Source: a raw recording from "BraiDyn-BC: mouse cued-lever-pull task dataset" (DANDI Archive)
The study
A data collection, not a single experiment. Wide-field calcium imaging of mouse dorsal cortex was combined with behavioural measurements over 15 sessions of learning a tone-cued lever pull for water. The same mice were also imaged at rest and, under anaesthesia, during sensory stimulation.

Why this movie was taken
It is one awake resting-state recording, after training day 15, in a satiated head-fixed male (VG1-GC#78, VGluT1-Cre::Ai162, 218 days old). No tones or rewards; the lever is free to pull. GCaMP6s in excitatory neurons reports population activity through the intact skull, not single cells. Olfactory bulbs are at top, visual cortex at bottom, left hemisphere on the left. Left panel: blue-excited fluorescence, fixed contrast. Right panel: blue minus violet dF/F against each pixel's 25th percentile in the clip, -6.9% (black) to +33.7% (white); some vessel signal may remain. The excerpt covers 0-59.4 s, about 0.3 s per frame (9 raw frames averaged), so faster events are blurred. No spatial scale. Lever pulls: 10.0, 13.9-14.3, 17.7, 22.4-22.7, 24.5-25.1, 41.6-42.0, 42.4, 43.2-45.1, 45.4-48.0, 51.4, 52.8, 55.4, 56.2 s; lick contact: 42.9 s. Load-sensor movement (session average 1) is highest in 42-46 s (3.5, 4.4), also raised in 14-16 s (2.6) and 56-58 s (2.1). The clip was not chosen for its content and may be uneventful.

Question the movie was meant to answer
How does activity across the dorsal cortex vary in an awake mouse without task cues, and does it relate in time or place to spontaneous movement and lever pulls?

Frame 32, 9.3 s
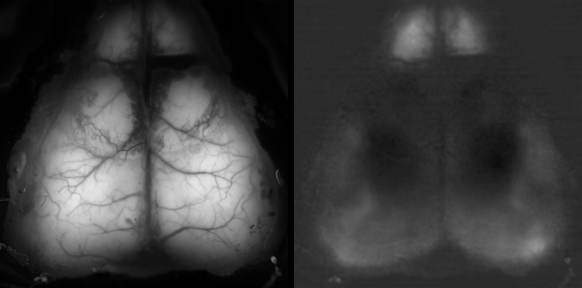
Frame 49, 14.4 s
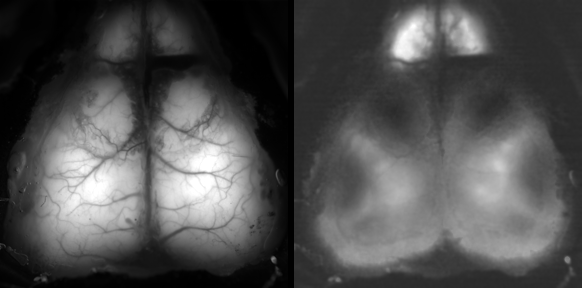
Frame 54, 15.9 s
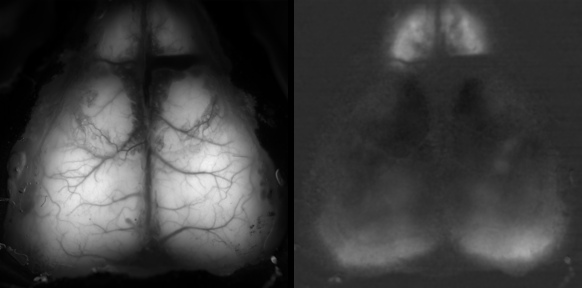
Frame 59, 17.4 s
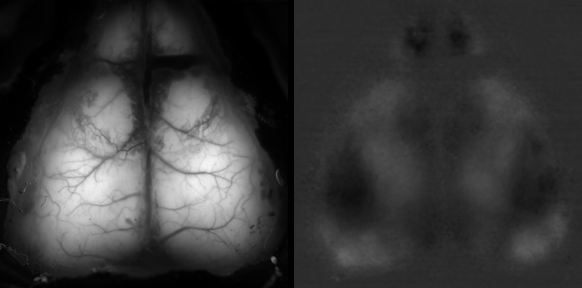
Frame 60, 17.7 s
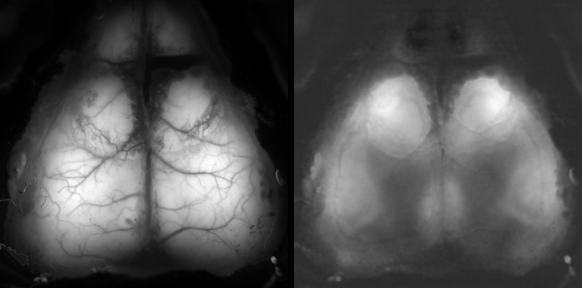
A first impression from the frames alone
Posterior cortex is often already raised just before a self-initiated pull. Shown: posterior cortex is raised at 9.3 s (pull 10.0), 13.5 s (pull 13.9), weakly at 17.4 s (pull 17.7), weakly and mainly on the left at 23.7 s (pull 24.5), 40.5 s (pull 41.6), 50.7-51.0 s (pull 51.4), 52.5 s (pull 52.8) and 55.8 s (pull 56.2). The bulbs are clearly raised in several of these, including 9.3, 13.5, 23.7 and 52.5 s. This is more consistent than any frontal pattern, since pulls otherwise meet either frontal bursts or limb-centred states. Counterexamples: posterior cortex is low at 21.9 s before the 22.4 s pull and lowest at 54.6 s before the 55.4 s pull. It is also raised without a pull (15.9, 32.1, 33.9 s). Established: running and arousal raise V1 activity in awake mice. Inference: a small rise in arousal or a preparatory body, eye or facial movement may open the window in which this satiated mouse pulls, so the precursor would be a state and not a motor command. Chance is not excluded, because posterior cortex is raised often and I picked the examples.

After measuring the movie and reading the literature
No reliable visual-cortex rise before lever pulls
In one resting mouse the back of the cortex was clearly bright before 5 of 10 lever pulls, which is no more than randomly shifted times give, and the change that does go with pulls comes as they start and just after.

What could not be tested comes first: no pupil, face or full-rate movement signal is in these files, and ten pulls in 60 s leave a rise smaller than about 3% dF/F open.

The reader proposed that posterior cortex, often with the olfactory bulbs, is already active in the second before a satiated mouse pulls its lever. I measured each region in every frame and compared the 0.9 s before ten pulls with the same windows slid through the clip.

The pictures are mostly real, the regularity is not. Visual cortex is clearly raised before 5 of 10 pulls (10.0, 13.9, 51.4, 52.8, 56.2 s), near the median or below before the rest, and has dropped to -1.5% before the 41.6 s pull. The mean, 5.4%, lies within chance (4.6 +/- 1.8%, p=0.31). Posterior cortex exceeds 3% half of the time, so about seven of ten shifted windows look like precursors. Conversely, only 2 of 14 visual rises are followed by a pull within 0.9 s, as chance predicts. Two good examples follow another pull closely; in the eight isolated pulls the effect is nil (p=0.56). Left and right hemispheres alone are not significant, and regressing out load leaves z +0.02.

The test can detect a real event: frontal and lateral cortex is active at pull onset (p=0.01), with bursts around 8 of 10 pulls. Before the pull, however, frontal cortex is not raised either, so neither region is a shown precursor. Bulb, limb and posterior cortex rise after onset.

Against my reading: the pre-pull sign is positive in all three resting clips, the rise over baseline reaches p=0.09, and one task clip gives p=0.03 with three pulls. For it: the other resting mice give p=0.16 and 0.42, the same mouse in the task is low before 12 bouts (p=0.97), and pooled resting clips give p=0.17, or 0.51 for isolated pulls. Over five awake movies, 10 of 36 onsets are clearly raised, against about 11 expected.

Posterior cortex and bulbs do covary with movement in 2-s bins (r=0.80 and 0.77). That this is arousal is inference; it agrees with the dataset paper, where V1 and bulb traces match pupil dilation around task pulls in one session. The nearest opened study of self-initiated pulls, PMC9671502, found visual cortex the least early predictor. Nothing established here is new.

Verdict: chance overlap with an often raised, movement-linked signal, in these clips.

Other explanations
1) A small true arousal precursor (about 8%). For: the positive trends above. Against: 8 isolated pulls z -0.07; the same mouse's 12 task bouts go the other way (p=0.97; task, so not a like-for-like refutation).
2) Body or face movement beginning before the sensor-defined pull and driving posterior cortex (about 5% as a general account; plausible for single cases such as 13.9 s, load 0.9 in 12-14 s). For: load correlation; regressing out load shrinks the effect from z +0.13 to +0.02; the source paper saw forepaw and nose move before pull onset in one task session. Load in 2-s bins cannot settle order.
3) A motor command or readiness signal in visual cortex (below 1%). Against: no pre-pull significance; not directly tested.
4) Motion, blood-flow or display artefact (about 1%). Shift at most 0.05 px; left and right panel visual traces r=0.97; uncorrected panel p=0.28. The violet channel is not available separately, so residual vessel signal is not excluded.

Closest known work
PMC9671502 (opened, passages), nearest: Mitelut et al., wide-field calcium imaging of self-initiated rewarded lever pulls in mice. Same: cortical activity before self-initiated pulls. Differs: water-deprived, rewarded, many trials; limb cortex generally the most informative, visual cortex the least early, pre-pull variance changes in areas excluding visual cortex. Left as new here: nothing established.
PMC12307678 (opened): same dataset, cued task, V1 and bulb traces match pupil.
PMC5883328 (opened, passages): running/arousal depolarises then hyperpolarises V1; voltage imaging, no lever.
PMC10120783 (opened, passages): before spontaneous locomotion, anterior M2 activation and M1/M2 connectivity increase; frontal and locomotion.
PMC12871110 and PMC10238096 (not opened; abstract openings): pre-movement motifs; arousal-linked neuromodulatory axons.

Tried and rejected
Other windows, rise over baseline, visual minus cortex or front (p>=0.09), thresholds 3-5%, null without 41.1-48.6 s, uncorrected panel, pixel map, alignment -2 to +1 frames (p 0.20-0.52), isolated pulls, left and right ROI separately, load regression, converse (rise to pull), pooling over 3 resting and 5 awake movies. None makes the pre-pull rise significant. Many tests were run without correction. Not possible: full frame rate, pupil, face, whole sessions. ROIs placed by eye on mean and variance maps.
Processing: 9-frame averaging blurs timing by up to 0.3 s and could smear onset activity into a window, so only frames ending at or before the listed onset were used; onsets are listed to 0.1 s. The per-clip 25th-percentile baseline does not change the shift test. The excerpt is 60 s of a 600 s session with 10 pulls, which limits power; blue-minus-violet subtraction is unlikely to have created the pattern (uncorrected panel r=0.97).

